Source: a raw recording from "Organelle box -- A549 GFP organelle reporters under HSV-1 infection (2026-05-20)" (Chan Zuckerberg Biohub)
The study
Live A549 human lung adenocarcinoma cells, each well carrying one GFP-tagged organelle marker, are filmed uninfected or with mCherry-tagged herpes simplex virus 1 (HSV-1) at MOI 3. The collection pairs organelle, label-free, nuclear and virus signals over time.

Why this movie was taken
It is one of nine uninfected control fields (well A3) with the GFP-LAMP1 marker, for comparison with 15 infected fields (well B3). Fields of one well may overlap and are not independent replicates. Four panels show one field: top left, GFP-LAMP1 (lysosomes), a maximum projection that may not span the cells' whole depth; top right, phase reconstructed from brightfield, one plane; bottom left, the virus's mCherry channel, one plane; bottom right, Hoechst (DNA), one plane. Spinning-disk confocal, 0.349 µm per pixel. There are 8 frames, at 0, 3, 6, 9, 12, 15, 18 and 21 h after virus was added to the infected wells; cells can move, divide or detach unseen between frames. Fluorescence is reduced in size, with fixed contrast and gamma 0.7; the brightest parts can saturate. Bleaching, drift and focus are not corrected. The field was not chosen for what it shows and may be uneventful.

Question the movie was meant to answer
Without infection, what do the LAMP1 signal, cell outlines, nuclei and mCherry channel look like over 21 h, and does anything change?

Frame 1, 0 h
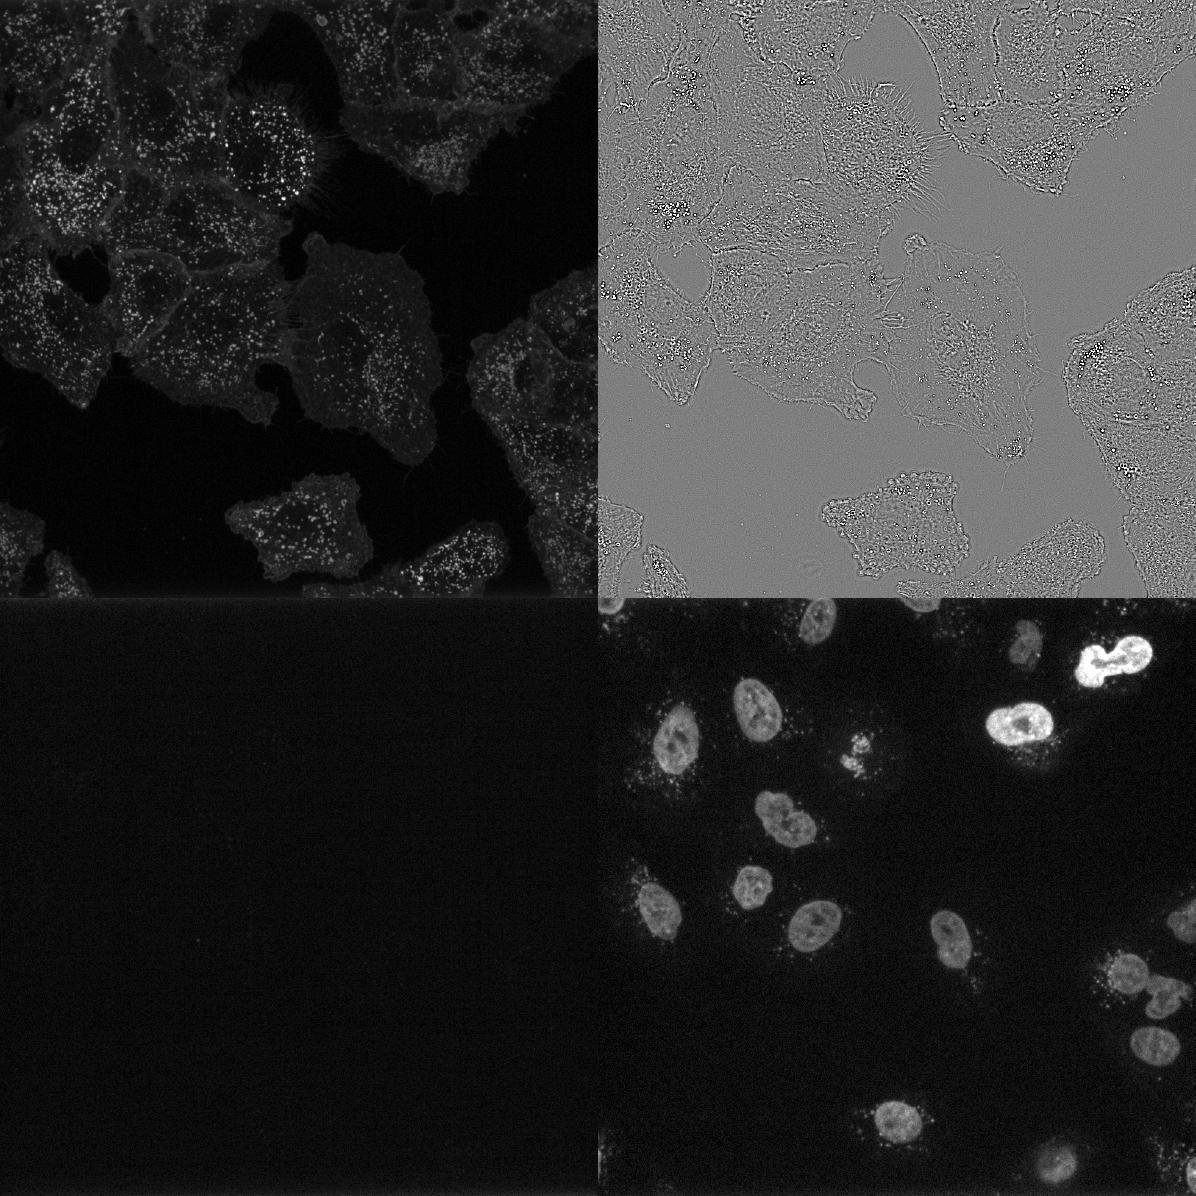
These are A549 cells, a lung adenocarcinoma line that grows as flat, motile epithelial islands. LAMP1 is a heavily glycosylated protein of the late endosome and lysosome membrane. Lysosomes are acidic degradative compartments that motors carry along microtubules between the region around the nucleus and the cell edge. HSV-1 would take over the nucleus and the membrane traffic, so this uninfected well shows what growth, migration, division and repeated imaging do on their own.

The cells are adherent and well spread, with nearly a third of the substrate open. GFP-LAMP1 marks many separate puncta, often densest around dark nuclei, over a weaker haze that is probably tagged protein in transit or at the cell surface. Most nuclei are smooth or lobed interphase nuclei with dark nucleoli. Two stain far more strongly, one of them dumbbell-shaped. They are three to four times brighter per area but only about 1.5 times larger in plane than most, so dye uptake probably contributes more than extra DNA. Faint Hoechst specks beside nuclei coincide with LAMP1 puncta, so many are probably dye trapped in lysosomes.

One cell at the upper island's edge is probably in early mitosis: its DNA is in irregular clumps, its lysosomes ring a cleared centre, and fine retraction fibres tether its margin. Early death is less likely but not excluded. The mCherry channel is essentially blank, as expected without virus.

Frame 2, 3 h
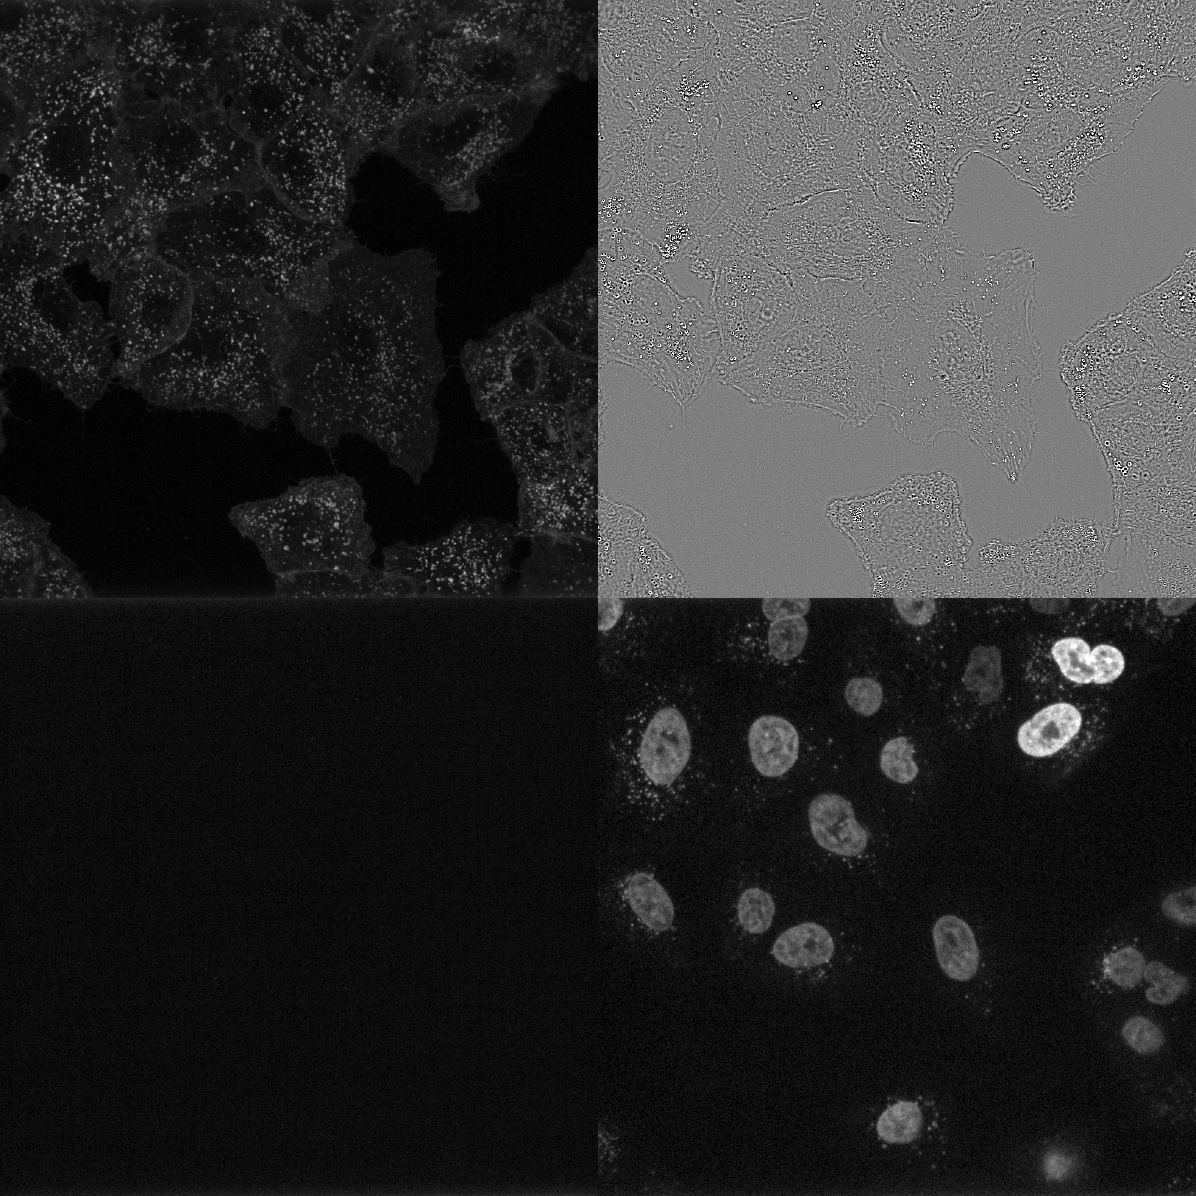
The likely mitotic cell has probably completed division. Its condensed DNA is gone, and two small, evenly stained nuclei, one round and one notched, now lie nearby. Their size, position and decondensed chromatin fit daughters in early G1, which favours mitosis over death, although anaphase and cytokinesis fell between frames. The spiky retraction fibres have gone and flat cells cover the site, as expected when daughters use adhesion left at the old footprint to respread.

The islands are also spreading: cells have closed the upper gap to the neighbouring group, probably through actin-driven protrusion. Several nuclei have become smoother or broader, perhaps flattened by this spreading, though focus could contribute. The strongly stained dumbbell nucleus has drawn its two lobes together while its neighbour became oval, so these shapes are changeable and the intense staining has not led to visible collapse.

LAMP1 remains in dispersed, partly perinuclear puncta, and mCherry stays blank.

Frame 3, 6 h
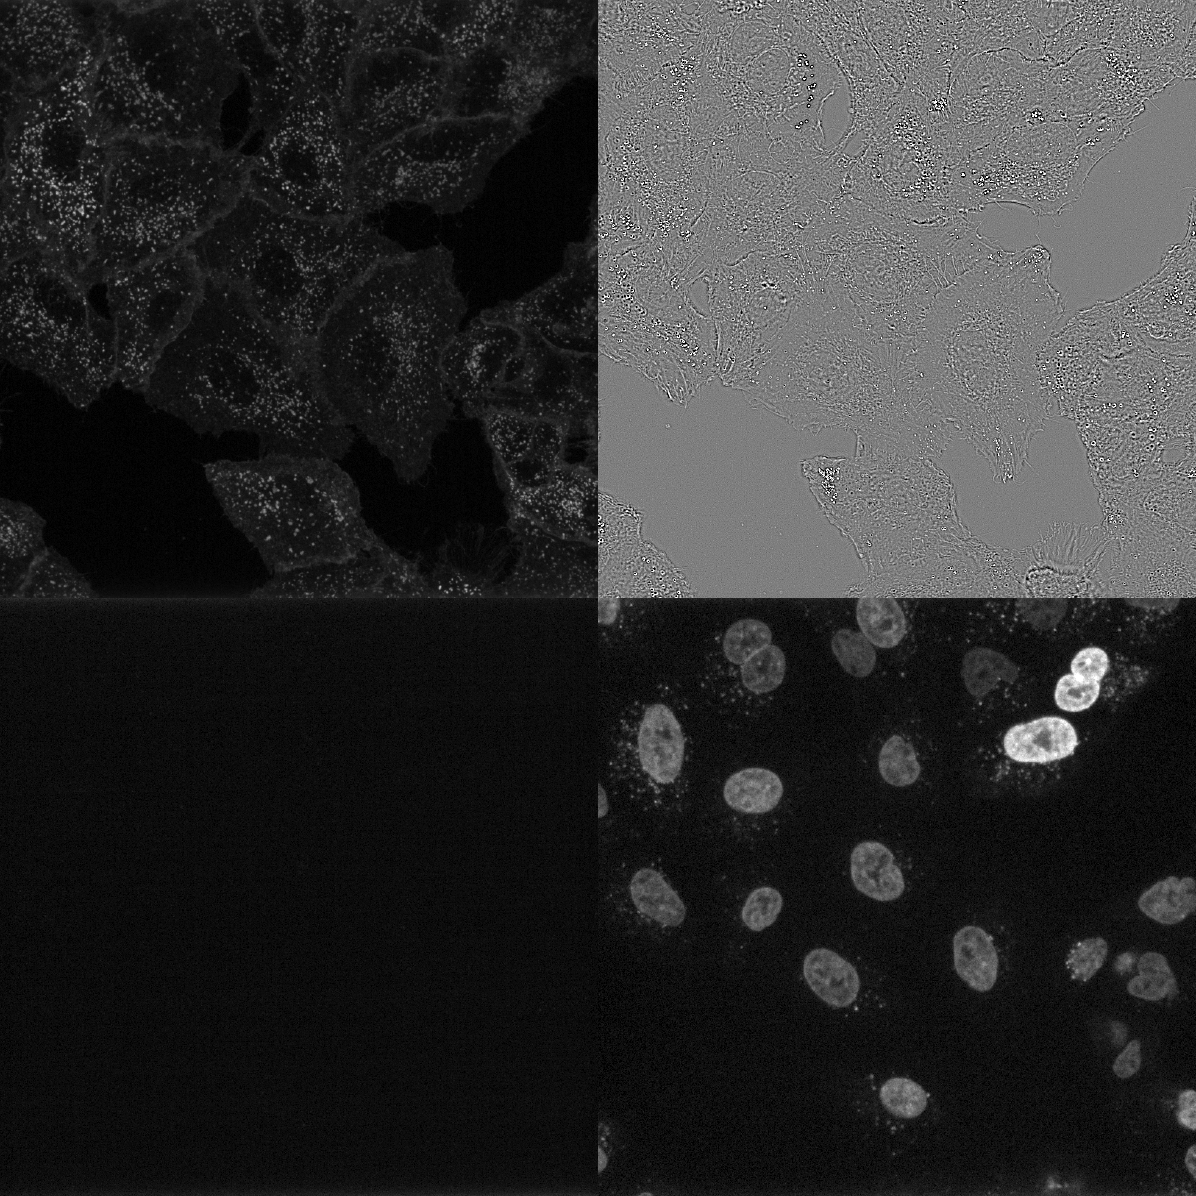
The islands continue to spread and join: the lower cell has broadened and pushed its margin toward its neighbour, and cells on either side of the central gap now almost meet, probably driven by actin protrusion and the pull of free space. A cell at the lower edge does the opposite. It has rounded up, leaving a fan of retraction fibres where its flat sheet had been. This suggests entry into mitosis, but its DNA is barely in view, so detachment or death remains possible.

In the right-hand island another cell has probably divided: its single oval nucleus has given way to two small, dim nuclei, and LAMP1-marked borders now split its former area into small, rounded cells. A small DNA body just above lies in its own dark, LAMP1-outlined space beside a lobed nucleus, so it may be the edge of an out-of-plane nucleus rather than a micronucleus.

The presumed daughter nuclei still look like G1: the notched one has smoothed, while the other has probably migrated to a neighbouring nucleus. The strongly stained dumbbell has turned and its neck narrowed; the broad bridge that joined its lobes at 0 h favours one lobed nucleus over two touching ones.

LAMP1 puncta remain dispersed but look somewhat dimmer; thinning or bleaching could explain this. mCherry stays blank.

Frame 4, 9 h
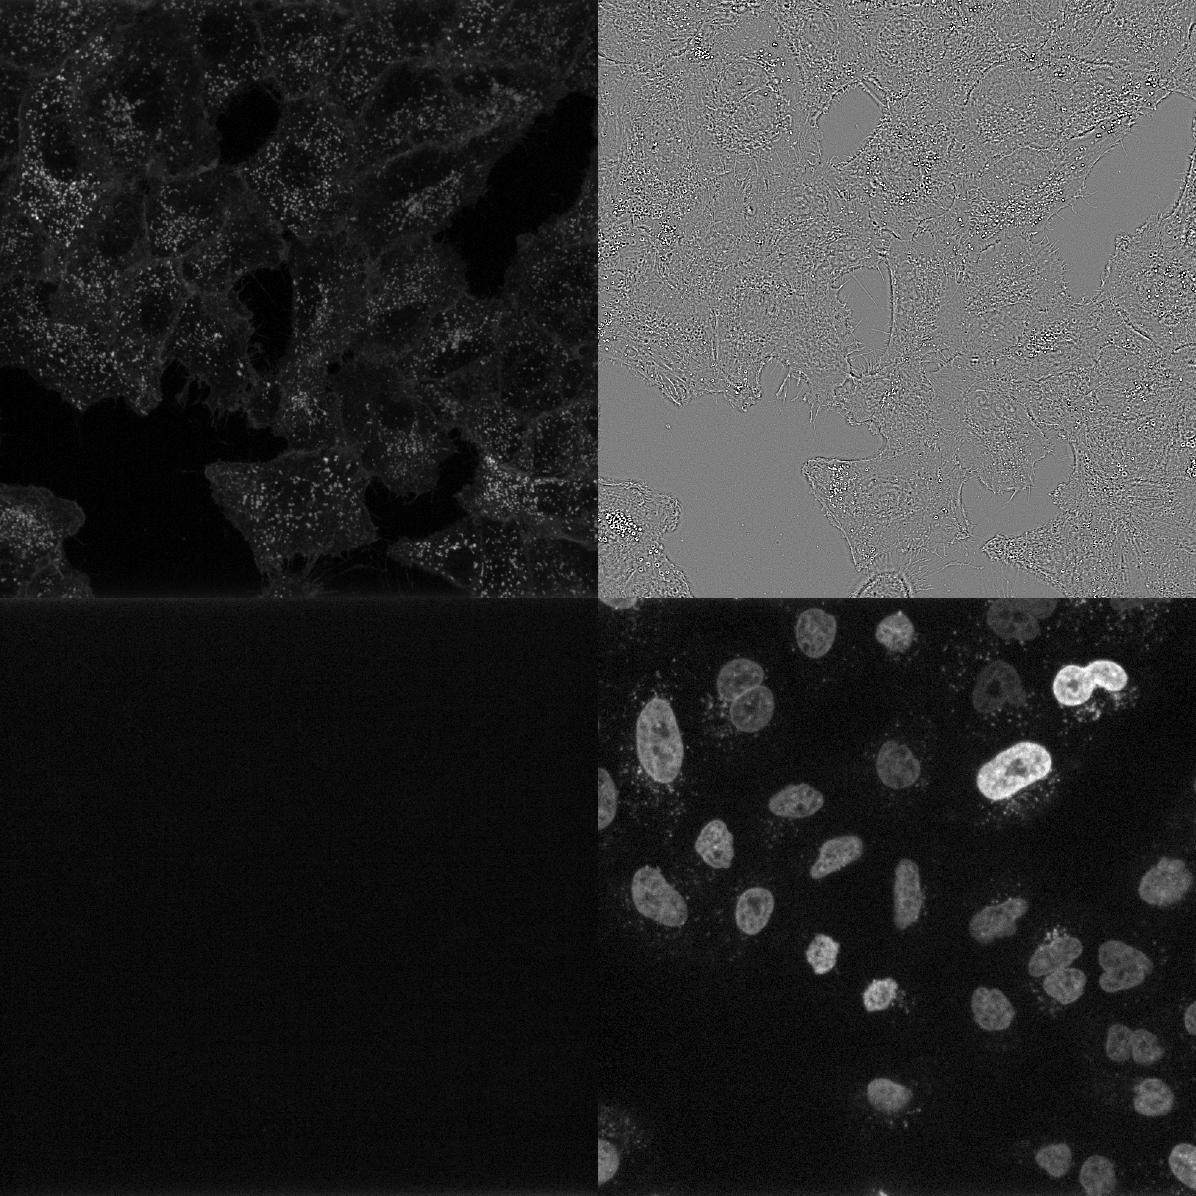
Several cells have probably divided since 6 h. In at least three places, a large interphase nucleus has given way to two smaller ones. The pair nearest the lower open space is the most compact and crumpled, which fits the most recent exit from mitosis, with chromatin still decondensing. Mitosis itself fell between frames, so cell migration could account for some of these pairings.

The cell that rounded up at the lower edge has been replaced by flat cells and two small nuclei, favouring division over death. Another cell nearby is now rounded, with long retraction fibres, and may be entering mitosis. At the right, the two dim nuclei have come into plane as a matched touching pair, and a full-sized nucleus lies near where the small DNA body was, so that body was probably a nucleus partly out of plane.

Division probably also explains the new holes in the sheet, one between two presumed daughters: rounding cells pull away from their neighbours, and daughters need time to respread. Elsewhere, cells have closed the central gap by spreading.

The strongly stained two-lobed nucleus has turned again but remains joined. LAMP1 puncta are about as bright as at 6 h, so this interval shows little further fading. mCherry stays blank.

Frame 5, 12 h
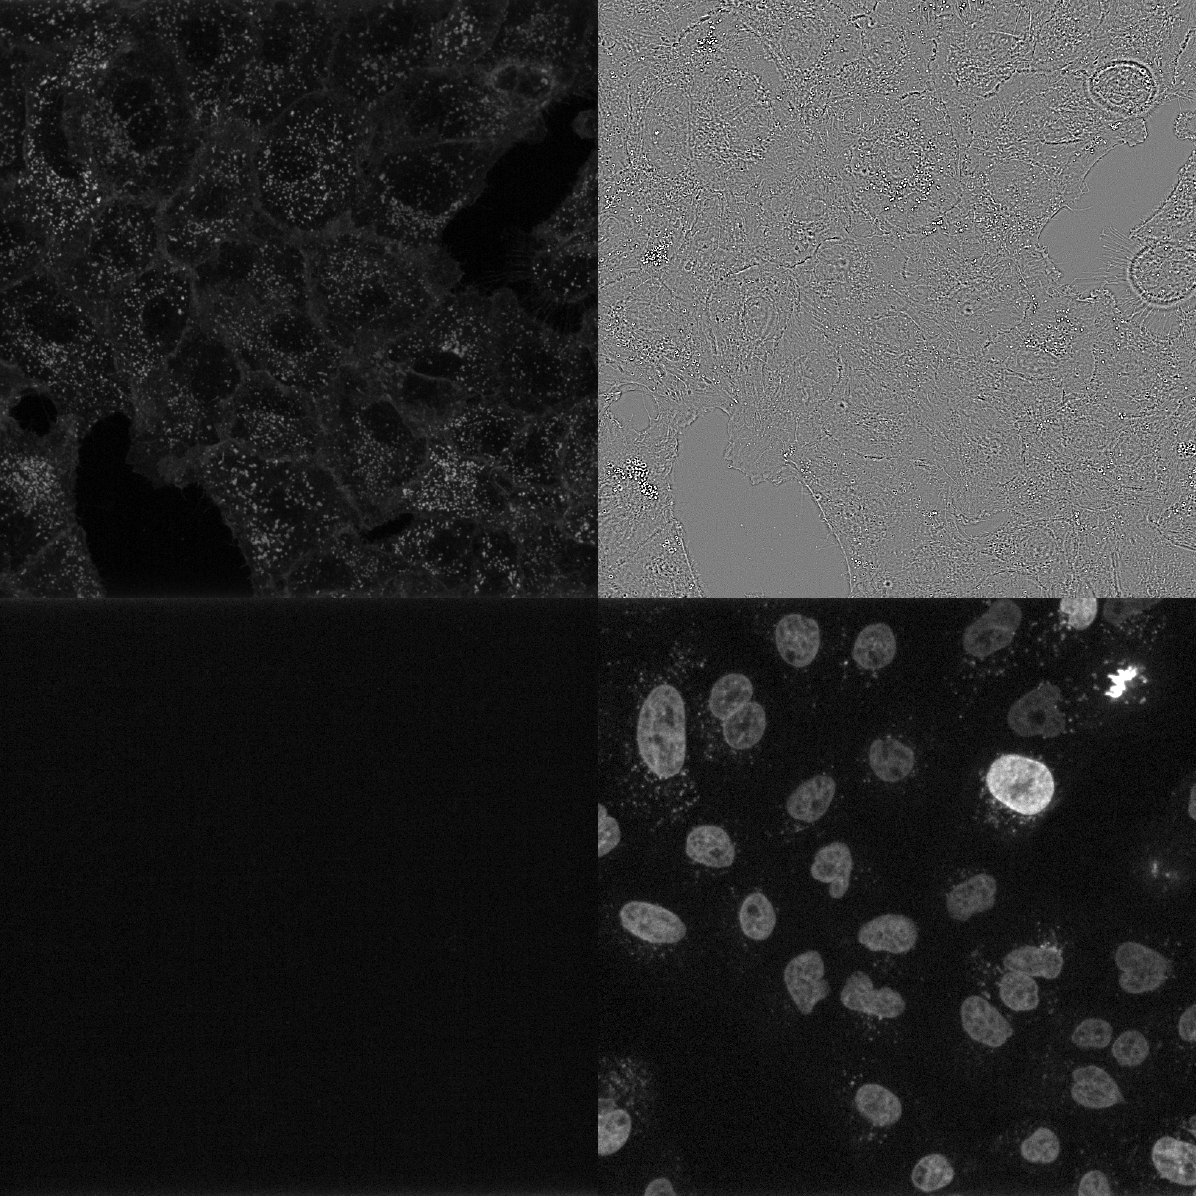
The strongly stained two-lobed nucleus has entered mitosis. Its lobes have given way to one compact, jagged chromosome mass inside a rounded cell, and LAMP1 surrounds a darker cell centre. This fits prometaphase or a metaphase plate, with both lobes' chromosomes probably gathered on a common spindle. The cell was therefore cycling despite its odd nucleus and intense staining; whether it will segregate its DNA normally is not yet visible. A second cell has rounded at the right edge, where a lobed nucleus lay at 9 h. Only faint DNA streaks are in plane, so mitosis is likely but death is not excluded.

The crumpled pair of nuclei has probably become two larger, dimmer, still lobed nuclei, supporting chromatin decondensation in early G1. Flat cells have closed the central holes and replaced the rounded cell at the lower edge, probably by respreading and migration; open substrate has halved since 9 h, to about 8% of the field. LAMP1 puncta continue the slow fading seen since 0 h, without a clear redistribution across the sheet. mCherry stays blank.

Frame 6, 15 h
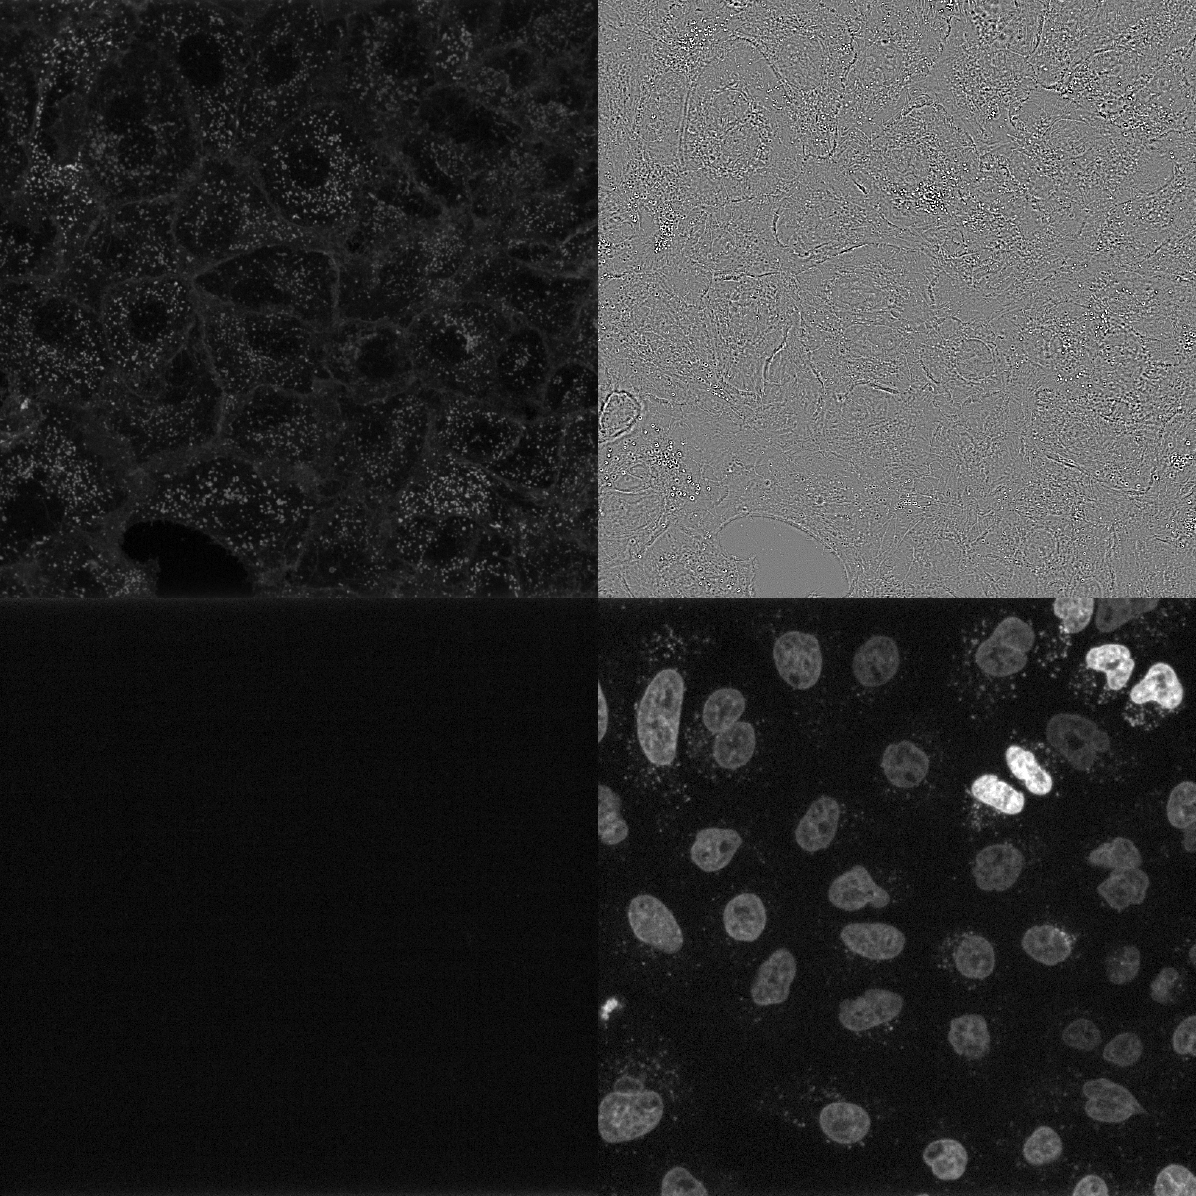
Both strongly stained cells have probably completed division. The jagged chromosome mass has given way to two similar-sized nuclei, each deeply notched. Its chromosomes therefore went to two poles rather than several, though smaller segregation errors would not show. The large oval nucleus, still in interphase at 12 h, has been replaced by two smooth, elongated nuclei side by side, so its whole mitosis fell between frames. All four daughters keep the intense stain, so they inherited either the bound dye or a trait that favours staining. Weak Hoechst export is one such trait: A549 cells export this dye through ABCG2, but only about 2–20% of a culture clears it strongly in a flow assay, and cloned cells regenerate both states [PMC5113006].

The rounded cell at the right edge is gone, and two small, lobed nuclei in flat cells nearby favour division over death. At the left edge, another cell has rounded around a compact, intense bar of DNA. This fits a metaphase plate, though the frame edge cuts the cell off and death is not excluded.

Spreading and new daughters have closed the upper-right gap and shrunk the lower one to a remnant. LAMP1 puncta remain dispersed, some ringing nuclei, and mCherry stays blank.

